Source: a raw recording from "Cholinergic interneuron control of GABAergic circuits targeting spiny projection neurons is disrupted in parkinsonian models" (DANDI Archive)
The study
The authors compare striatal circuits in brain slices from control and Parkinson's-model mice, asking how cholinergic interneurons, which release acetylcholine, influence the GABAergic interneurons that regulate spiny projection neurons.

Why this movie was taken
It is one of many repeated trials, collected to compare electrically evoked acetylcholine release between groups. It shows striatum in a live 280 µm sagittal slice from a male C57BL/6 Parkinson's-model mouse (file keywords mention dopamine depletion): mouse 1, slice 3, field 3, trial 2. Any drug present is not stated here. Two-photon imaging (920 nm) of GRAB-ACh3.0, a membrane sensor that brightens when it binds extracellular acetylcholine. Left: fluorescence, fixed contrast. Right: dF/F against the 3 s before the pulse, black -20% to white +150%, more heavily smoothed, dim pixels damped. The field is a disc 50 µm across; black corners and central dot are unscanned. Displayed pixels are 0.13 µm (enlarged 3x). 234 frames, about 51 ms apart, 0 to 11.97 s. A single electrical pulse, from a bipolar electrode outside the field, is logged at 4.95 s. Three-frame smoothing blurs fast timing; fine flicker is photon noise; motion and bleaching are uncorrected. No cell or structure is labelled.

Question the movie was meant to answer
Does the acetylcholine signal change around a single electrical pulse in this field, and if so when, where, how much and for how long?

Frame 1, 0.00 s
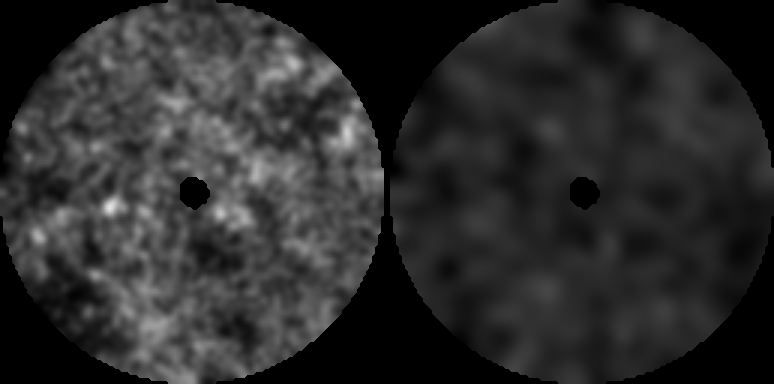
Cholinergic interneurons make up only a small percentage of striatal neurons, but their axons branch so densely that a 50 µm patch of neuropil like this one normally holds many release sites. Many of these cells fire spontaneously in slices, and acetylcholinesterase rapidly clears what they release. The acetylcholine reaches muscarinic receptors on spiny projection neurons and terminals, and nicotinic receptors on certain GABAergic interneurons and dopamine axons. Dopamine normally restrains cholinergic interneurons through D2 receptors, so dopamine loss could alter release, though one trial cannot show that.

The coming pulse should excite cholinergic axons directly, and perhaps other fibres too. GRAB-ACh3.0 on cell membranes will report the extracellular acetylcholine that results, not the firing itself.

For now the tissue is at rest, almost 5 s before the pulse. The sensor gives a mottled glow, as expected from membranes of fine, tangled processes. Brighter patches probably carry more sensor membrane rather than more acetylcholine, and the darker gaps several micrometres wide could be cell bodies, fibre bundles or vessels that lack it. The dF/F map stays near zero with only weak, noise-like mottling, so no local release stands out. Because dF/F is relative, a steady acetylcholine tone could still be present.

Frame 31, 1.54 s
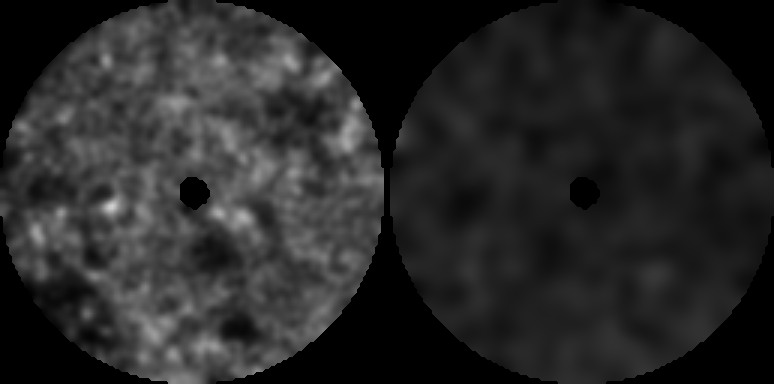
The striatal neuropil stays at rest, with no sign of a spontaneous acetylcholine release event large enough for GRAB-ACh3.0 to report here. The dF/F mottling remains weak and rearranges from moment to moment, and no patch brightens and then fades in one place as a local burst of release should. Cholinergic interneurons may still be firing: isolated, unsynchronised release from a few axons, cleared quickly by acetylcholinesterase, could stay below the photon noise, and a constant tone would be absorbed into the baseline.

The sensor signal does sink across the whole field, from about 5% above baseline to near zero by 1.2 s. So smooth and even a decline is probably early bleaching, although a falling acetylcholine tone would look the same.

The brighter membrane patches and the darker gaps keep their places, which supports reading them as fixed tissue structure rather than changing acetylcholine. The gap just below the centre is only about 5 to 6 µm wide, small for a whole spiny projection neuron soma, so it could be the edge of a cell body, a large process or a small fibre bundle.

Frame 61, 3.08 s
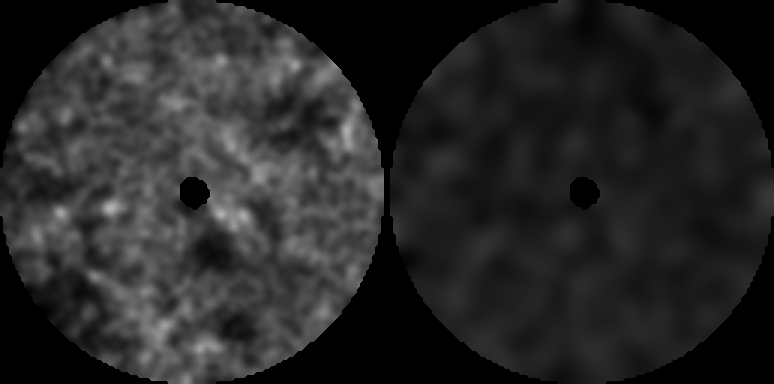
The striatal neuropil remains at rest, and its cholinergic axons show no coordinated release before the pulse. GRAB-ACh3.0 fluorescence does not rise across the field, and most faint dF/F patches reshuffle within a quarter of a second, as photon noise would. One spot above the centre, on membrane that is bright at rest, rises by roughly 8 to 10% at 1.95 to 2.00 s and soon fades; it is so near the noise limit that local release is only a possibility. In a slice, cholinergic interneurons lose much of the cortical and thalamic input that can synchronise them in vivo, so those still firing are probably doing so independently, each adding too little acetylcholine to stand out clearly.

Since about 1.95 s the tissue has been in the 3 s window that defines the baseline, so an average near zero is now partly built in. The resting signal still drifts down evenly, by a little under 1% per second, which fits bleaching better than any abrupt change in acetylcholine tone. The darker gaps hold their places, so the same tissue stays in view.

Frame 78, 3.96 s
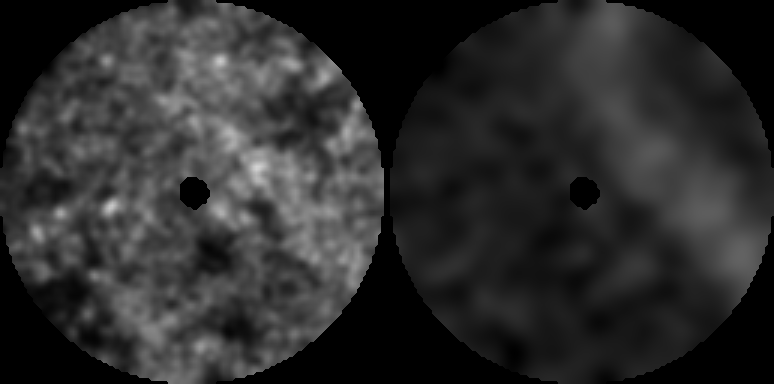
Cholinergic axons in this patch appear to have released acetylcholine spontaneously, about 1 s before the logged pulse. GRAB-ACh3.0 is quiet through 3.85 s. By 3.96 s it has brightened along a slanting band, roughly 8 to 13 µm wide, that crosses one side of the field from edge to edge. The rise is roughly 30% along the band's axis and 45 to 50% at its strongest spots, while the neuropil on the other side stays near baseline. Three-frame smoothing cannot move a response this far ahead of the pulse.

The elongated shape suggests several release sites firing together along one axon or a few neighbouring branches, perhaps after a spontaneous spike, with acetylcholine diffusing a short way before acetylcholinesterase removes it. The axon itself is not visible. Tissue movement in the imaging plane is unlikely because the surrounding structure stays in place to within about 0.05 µm.

Spontaneous release can therefore be large enough to stand out here, contrary to what I expected. The event also falls inside the baseline window, slightly raising F0 along the band.

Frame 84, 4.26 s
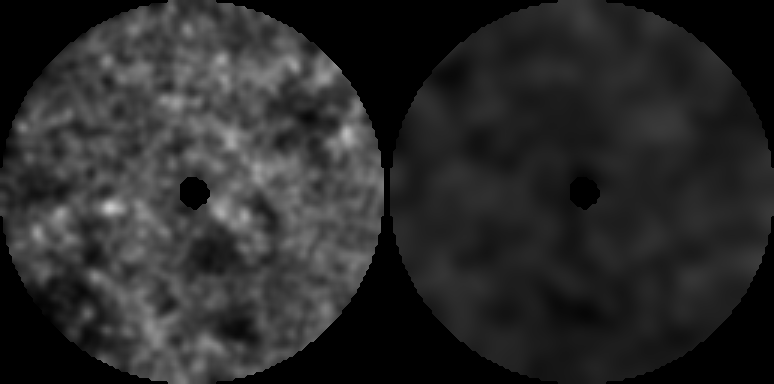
Acetylcholine released along the band is being cleared over a few tenths of a second. GRAB-ACh3.0 peaks at 4.01 s, at nearly 40% above its earlier level along the band's axis and more in small spots. It falls to about two-thirds of that peak by 4.11 s, just under half by 4.16 s and about 30% by 4.26 s. Acetylcholinesterase probably breaks down the transmitter while diffusion dilutes it: as the upper part of the band dims it spreads several micrometres to one side. The neuropil on the far side stays within about 2% of its level, so the release stayed local, and no second rise suggests one brief volley rather than sustained firing.

The band's lower end, at the field edge, is brightest and loses its signal a little more slowly at first; perhaps more was released there, or just outside view. The band rises along its whole length at about the same time, with no clear travel.

A smooth decay spread over several frames is what transmitter clearance and sensor unbinding would give, and a single-frame optical flash would not. The decay after the pulse will be a useful comparison.

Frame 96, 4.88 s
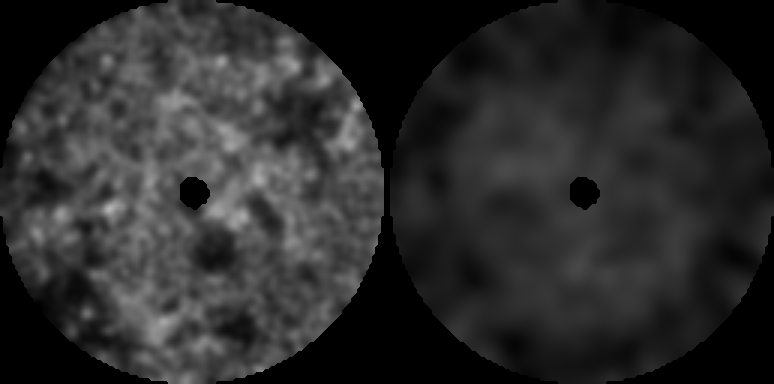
Cholinergic axons across this patch are probably beginning their response to the electrical pulse. Before that, the band's remaining signal fades to rest by about 4.4 to 4.5 s, and through 4.83 s the neuropil stays quiet with no second volley, so that event left no lasting acetylcholine signal. At 4.88 s GRAB-ACh3.0 brightens by roughly 15% over a broad central area, both sides of the field together, while the rim stays near baseline. Such breadth fits many axons recruited at once, unlike the earlier one-sided band.

The apparent lead over the 4.95 s pulse is within what three-frame smoothing can produce, since it mixes in the next frame, and this also dilutes the rise. The centred shape should not be read as release spreading from the middle: the disc and its unscanned centre suggest a spiral scan, which may have sampled the rim before the pulse and the centre after it. Spontaneous release cannot be excluded from this frame alone.

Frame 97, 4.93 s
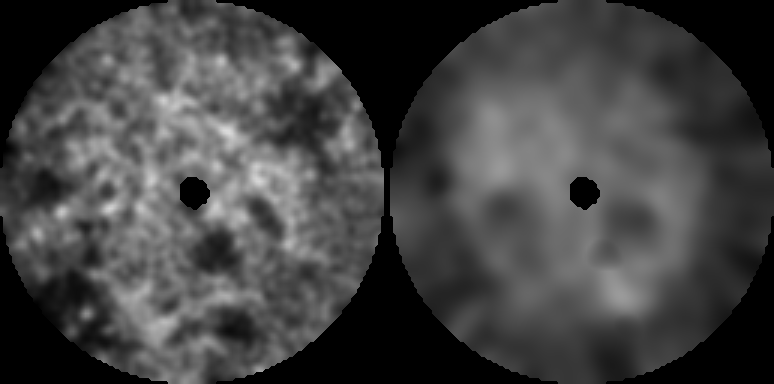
Cholinergic axons through most of this patch are now releasing acetylcholine together, almost certainly driven by the pulse. Within one frame GRAB-ACh3.0 climbs from about 12% to roughly 40 to 60% above baseline across the central neuropil, with local peaks near 80%. This is already stronger and far broader than the spontaneous band near 4 s. Many axons firing in synchrony probably flood the tissue faster than acetylcholinesterase can clear it, so their release sites merge into one field.

The response is uneven. The gap below the centre rises weakly, as expected where sensor membrane is sparse and dim pixels are damped. Two larger patches, one on either side of the centre, also lag; both are about twice as bright as their surroundings at rest, so they are not simply dark gaps, and they may receive less acetylcholine or contain fluorescence that cannot respond to it.

The rim has begun to rise too, to about 15%, which fits the scan-order explanation for its delay. Smoothing still hides the true onset, and this is probably not yet the peak.

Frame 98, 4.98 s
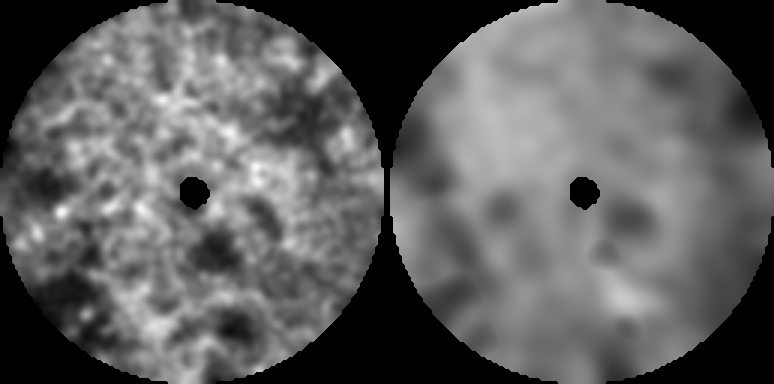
Acetylcholine release now fills nearly the whole patch, as expected if the pulse excited many cholinergic axons almost at once. GRAB-ACh3.0 climbs from roughly 40-60% to 65-85% above baseline across much of the central neuropil, with a local peak near 110% below the centre. The rim jumps from about 15% to 50% in one frame, and further in the upper left. That rapid catch-up favours scan order over a wave of release or acetylcholine diffusing outward, though smoothing limits the test.

The response is strongest in the upper-left neuropil and weaker along the right flank and in several rim patches, perhaps reflecting different densities of recruited axons or of responsive sensor. The two patches beside the centre, which I said lagged, now stand out as sharper low spots near 30-45%. A simple delay is therefore less likely than a cell body or process with few release sites, or fluorescence that cannot respond. The smoothed signal is still rising, so the peak is not yet established.

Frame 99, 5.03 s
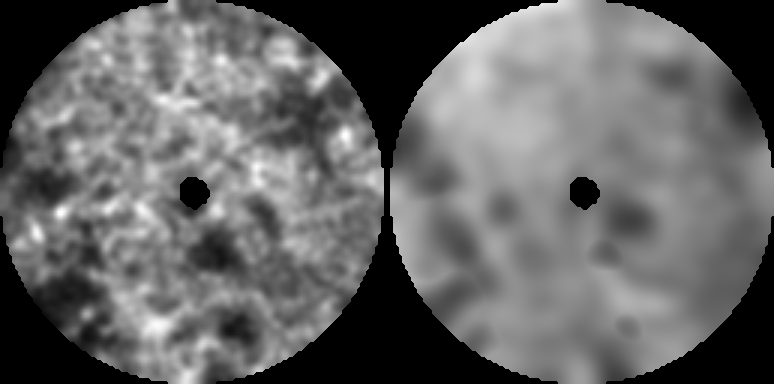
Acetylcholine appears to be near its peak, where binding to GRAB-ACh3.0 no longer clearly outpaces loss. The central neuropil holds at roughly 65 to 80% above baseline, while the upper-left rim climbs to about 110 to 125%. The rim as a whole reaches about 65 to 70%, close to the centre, so its one-frame lag still fits scan order; the upper left exceeds both, so that neuropil probably has denser recruited axons or more responsive sensor. The right flank is also still rising, to about 55%.

A single pulse probably triggers release lasting only milliseconds, so a climb over several frames mainly reflects smoothing, scan order and sensor binding rather than continued axon firing. The local peak below the centre has slipped from about 110% to 95%; it may have been partly noise, so I would not yet call it a release hotspot.

The two patches beside the centre remain low, near 25 to 45%, which further weakens the idea that they were merely delayed. A third patch near the upper-right rim barely responds at all, although it too is brighter at rest than its surroundings. The patch right of the centre gains only about a quarter as much light as its neighbours, so added background fluorescence alone cannot explain it: responsive sensor or acetylcholine must be scarce there.

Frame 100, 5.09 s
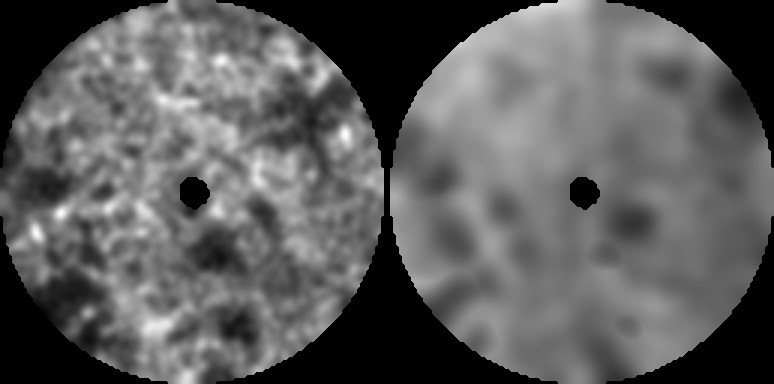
Clearance is starting to win over acetylcholine release across the patch. GRAB-ACh3.0 slips from roughly 65 to 80% above baseline to about 55 to 70% in much of the central neuropil, and from about 110 to 125% to 90 to 110% near the upper-left rim. The drop is broad, so the field-wide peak probably fell around 4.98 to 5.03 s, within about 0.1 s of the pulse, though smoothing blurs it. Acetylcholinesterase and diffusion are probably lowering free transmitter, and the visible fall also depends on how fast the sensor lets go of it.

The strongest neuropil loses the most in absolute terms, but the upper left and the weaker right flank both lose about 15% of their signal, as expected if clearance runs at a similar rate in both. No area brightens as the rest dims, which argues against an outward-spreading wave or a second volley. The weak patches stay in place, suggesting fixed tissue differences. One frame of decline cannot yet give the decay rate.

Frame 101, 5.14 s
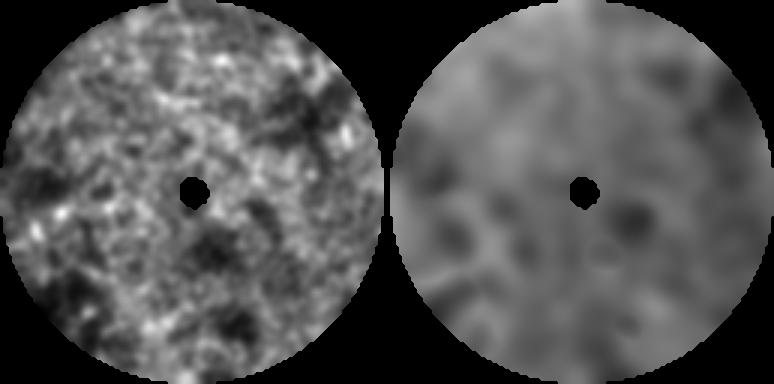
Clearance continues to outpace release, and acetylcholine bound to GRAB-ACh3.0 falls in nearly all the neuropil at once. Much of the centre drops from about 55-70% to roughly 45-57% above baseline, and the upper-left neuropil from about 85% to 65-70%. With two successive falls, the decline is now clearly more than flicker. The centre has lost roughly a third of its peak within about 0.1 to 0.15 s, as expected if the axons fired one brief volley and acetylcholinesterase and diffusion then lowered the transmitter.

The band near 4 s lost a similar share, a little over a third, in the 0.1 s after its own peak. Matching decay supports reading that band as acetylcholine on the same sensor, though it cannot by itself exclude an artefact.

The upper-left stays strongest and the right flank weaker. The patch just right of the centre remains low, near 10-15%, whereas its partner on the left is blending into the dimming neuropil. Fixed tissue differences still explain this better than delayed release.

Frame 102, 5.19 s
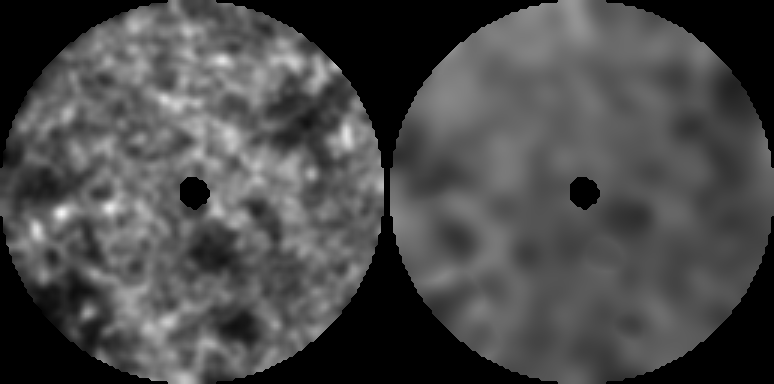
Clearance continues through the whole patch, and acetylcholine bound to GRAB-ACh3.0 is now a little over half its peak. Most of the central neuropil falls from roughly 45-57% to 35-46% above baseline, and the upper-left from about 65-70% to 50-55%. Nearly half the response has therefore gone within about 0.15 s of the peak. There is no plateau or rebound, so neither prolonged release nor a second volley is needed to explain the signal. Acetylcholinesterase and diffusion probably set the pace together with sensor unbinding, which this trace cannot separate.

The patch just right of the centre barely changes, near 10-15%, while its surroundings dim toward it, fitting a structure with little acetylcholine or responsive sensor.

The band near 4 s had fallen to just under half of its peak over the same interval. A small, local release should be diluted slightly faster than a field-wide one, so the two decays agree well with the same clearance acting on both.

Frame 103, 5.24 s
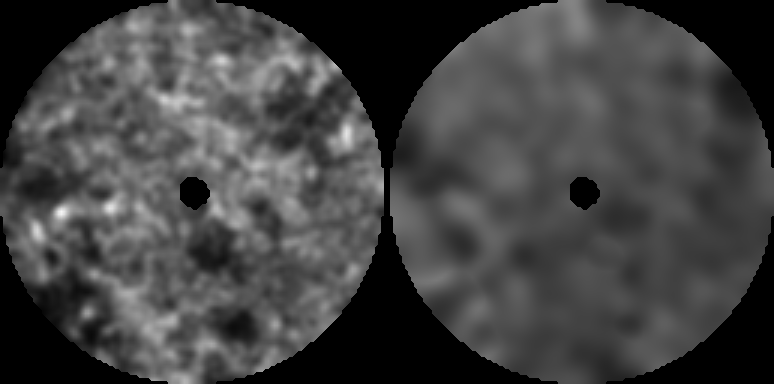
Clearance keeps lowering the acetylcholine bound to GRAB-ACh3.0, with the signal now a little under half of its peak. The central neuropil falls from roughly 35-46% to 25-36% above baseline, and the upper-left from about 50-55% to 40%. Strong and weak neuropil lose a broadly similar fraction of their signal, so acetylcholinesterase, diffusion and sensor unbinding probably act at similar rates across them. The regional contrast at the peak then more likely reflects how much transmitter was released, or how responsive the sensor was, than locally slower clearance.

A few small patches on the left flank hold near 50% while their surroundings dim. They could mark lingering acetylcholine, but one frame of difference is close to the flicker. The patch just right of the centre stays low, near 13%, and is blending into the fading neuropil, as expected for a weak responder. No second release appears, and the tissue has not yet returned to rest.

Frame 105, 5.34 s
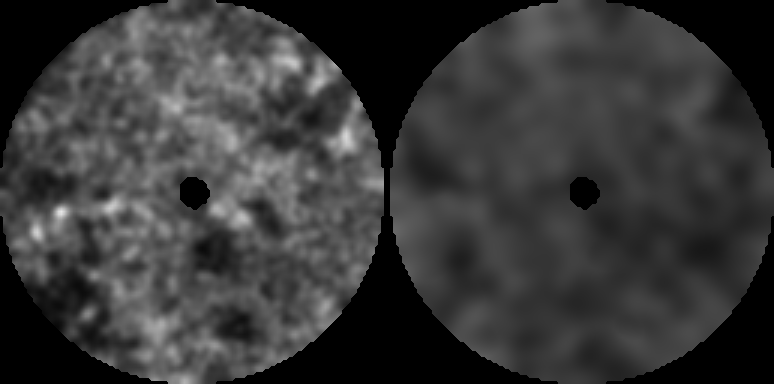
Clearance continues but is slowing in absolute terms, as expected when both free acetylcholine and sensor-bound acetylcholine are running down. GRAB-ACh3.0 in the central neuropil falls from roughly 25-40% to 15-25% above baseline over two frames, about a fifth to a quarter of its peak. Since about 5.1 s the signal has roughly halved every 0.13 to 0.15 s, close to a single exponential. That is faster than the sensor off-rates often reported elsewhere, so sensor unbinding need not be much slower than acetylcholinesterase and diffusion here.

The brighter patches on the left flank persist at 5.29 s, then fall to about 30-35% by 5.34 s and largely merge with their surroundings. Acetylcholine may have lingered there slightly longer, but this does not amount to sustained release. The upper-left neuropil stays modestly stronger than the right flank, which is near 10-15%. The tissue is approaching rest, with no second volley.

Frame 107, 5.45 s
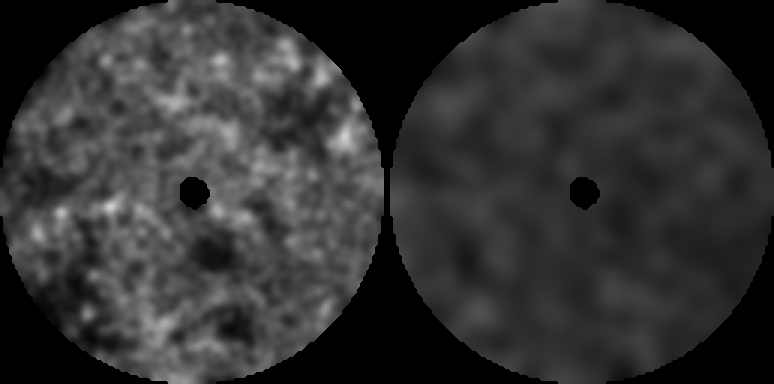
Clearance is well advanced, and most of the acetylcholine bound to GRAB-ACh3.0 is gone about half a second after the pulse. The central neuropil falls from roughly 15-25% to 8-15% above baseline, perhaps a seventh of its peak, and the right flank to about 9%, no longer much weaker than the rest. The fall still fits the earlier halving time, with no obvious slow tail yet. That suggests acetylcholinesterase and diffusion are not being overwhelmed, and that few axons are still releasing together.

The upper-left neuropil is now only a few percent stronger than the rest. Small patches near the left rim hold at about 20-25% while their surroundings dim, but this is near the flicker, and adjacent frames share data through smoothing, so lingering transmitter there is only a possibility.

The neuropil has not dipped below baseline. Cholinergic interneurons often pause after a synchronous burst in other preparations, but any such pause would be masked here by the residual signal.

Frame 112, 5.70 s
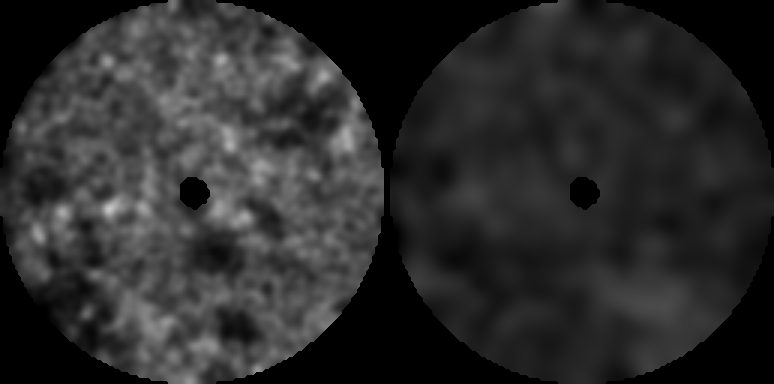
The neuropil has cleared most of the evoked acetylcholine, but its clearance is slowing about 0.75 s after the pulse. GRAB-ACh3.0 in the central neuropil drifts from roughly 8-15% to about 1-8% above baseline. Bleaching had already carried the field about 3% below baseline just before the pulse, so the tissue is really still some 6 to 7% above that level, about a tenth of the peak and more than continued halving predicts. A small slow tail therefore remains, perhaps from transmitter leaving the tissue by diffusion, slow unbinding by some of the sensor, or scattered late release.

One area differs: beside the gap near the lower rim, a patch 12 to 15 µm across starts to rise at 5.60 s and reaches about 18-22% by 5.70 s, some 15% above the neuropil around it. It overlaps the spot below the centre that responded strongly to the pulse. Its axons may have released acetylcholine again locally, perhaps as spontaneous firing resumes, but smoothing links these frames, so it remains only a candidate.

The small left-rim patches fade, weakening the idea of lingering transmitter there. Scattered spots near or below baseline sit mostly in sensor-poor tissue and do not establish a pause in cholinergic firing.

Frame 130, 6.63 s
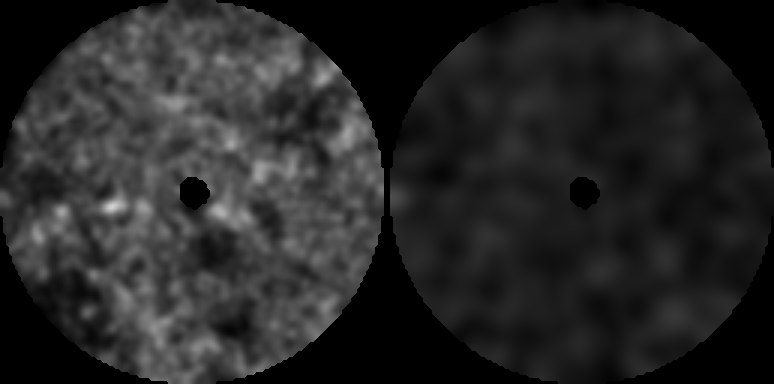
The neuropil has returned close to rest, with the slow remainder of the evoked acetylcholine signal fading over the second after 5.70 s and no second field-wide release by about 1.7 s after the pulse. GRAB-ACh3.0 eases from about 1-8% to within a few percent of baseline over most of the patch, and the remaining mottling reshuffles like noise. Allowing for bleaching, the tail was still about 6% at 5.9 s, 3% at 6.3 s and no more than 1 to 2% now.

The candidate patch beside the gap near the lower rim lasts longer than I could judge before. It stays about 10 to 15% above the surrounding neuropil until 6.1 s, with a second swell near 6.06 s, is faint at 6.16 s, and has largely blended in by 6.32 s. Those moments span far more than the smoothing, so local acetylcholine release is more plausible. A single brief release should have halved faster, so a few axons may have fired repeatedly. The tissue shifts sideways by only about 0.1 µm, too little to explain so broad a patch, though a change of focus is harder to exclude.

Any small deficit cannot be read as a cholinergic pause while bleaching continues.

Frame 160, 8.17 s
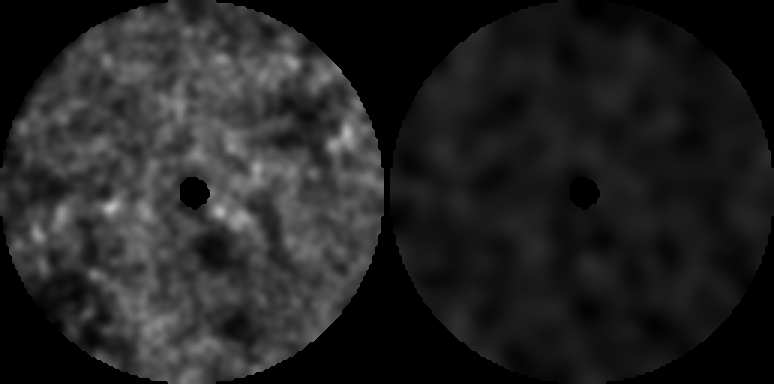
The striatal neuropil stays at rest from 1.7 to 3.2 s after the pulse, with no renewed acetylcholine release that stands out, either field-wide or as a brief band like the one near 4 s. GRAB-ACh3.0 sinks smoothly from about 1% to about 5% below baseline. The candidate site beside the gap near the lower rim does not brighten again, so if its axons did fire repeatedly, that activity has stopped. Faint spots at the left rim come and go like flicker.

The deficit deepens slowly and evenly from centre to rim, in line with the decline already under way before the pulse. Bleaching is therefore the likeliest cause, helped by the last of the evoked tail disappearing. In other preparations, cholinergic pauses usually last a few hundred milliseconds and then end, which this trend does not do, though a small fall in acetylcholine tone could be hidden in it. The dark gaps and bright membrane patches hold their places, so tissue movement has not hidden a large response.

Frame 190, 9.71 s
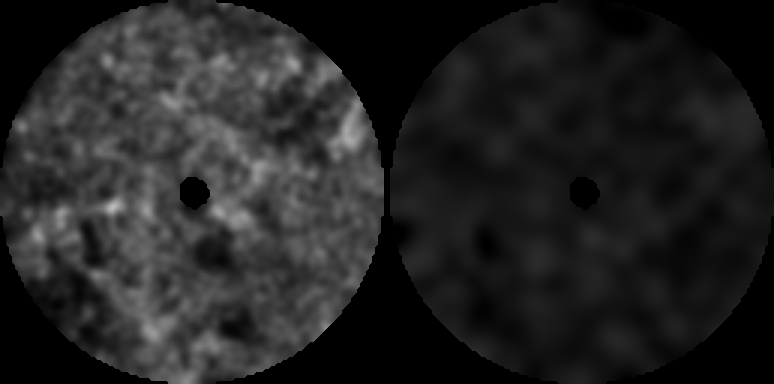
The striatal neuropil stays at rest up to about 4.8 s after the pulse, with no field-wide return of acetylcholine release. GRAB-ACh3.0 lies about 5 to 6% below baseline, and most of its faint bright and dark spots change places from one moment to the next like flicker. One spot above the centre brightens by roughly 10% at 9.30 to 9.40 s and then fades, in the same place as the faint rise near 2.0 s. A few axons there may release acetylcholine occasionally, but both rises are close to the noise, so this is only a candidate. A small spot on the left flank looks darker at 9.71 s, but it lies in sensor-poor tissue and appears only at that moment, so it does not show a local fall in acetylcholine.

The deficit keeps deepening slowly, without recovery, as continued bleaching would make it. That argues against a brief cholinergic pause, although a lower tone cannot be separated. Any cholinergic interneurons still firing are probably unsynchronised, their release mostly cleared before it builds up to a detectable level.

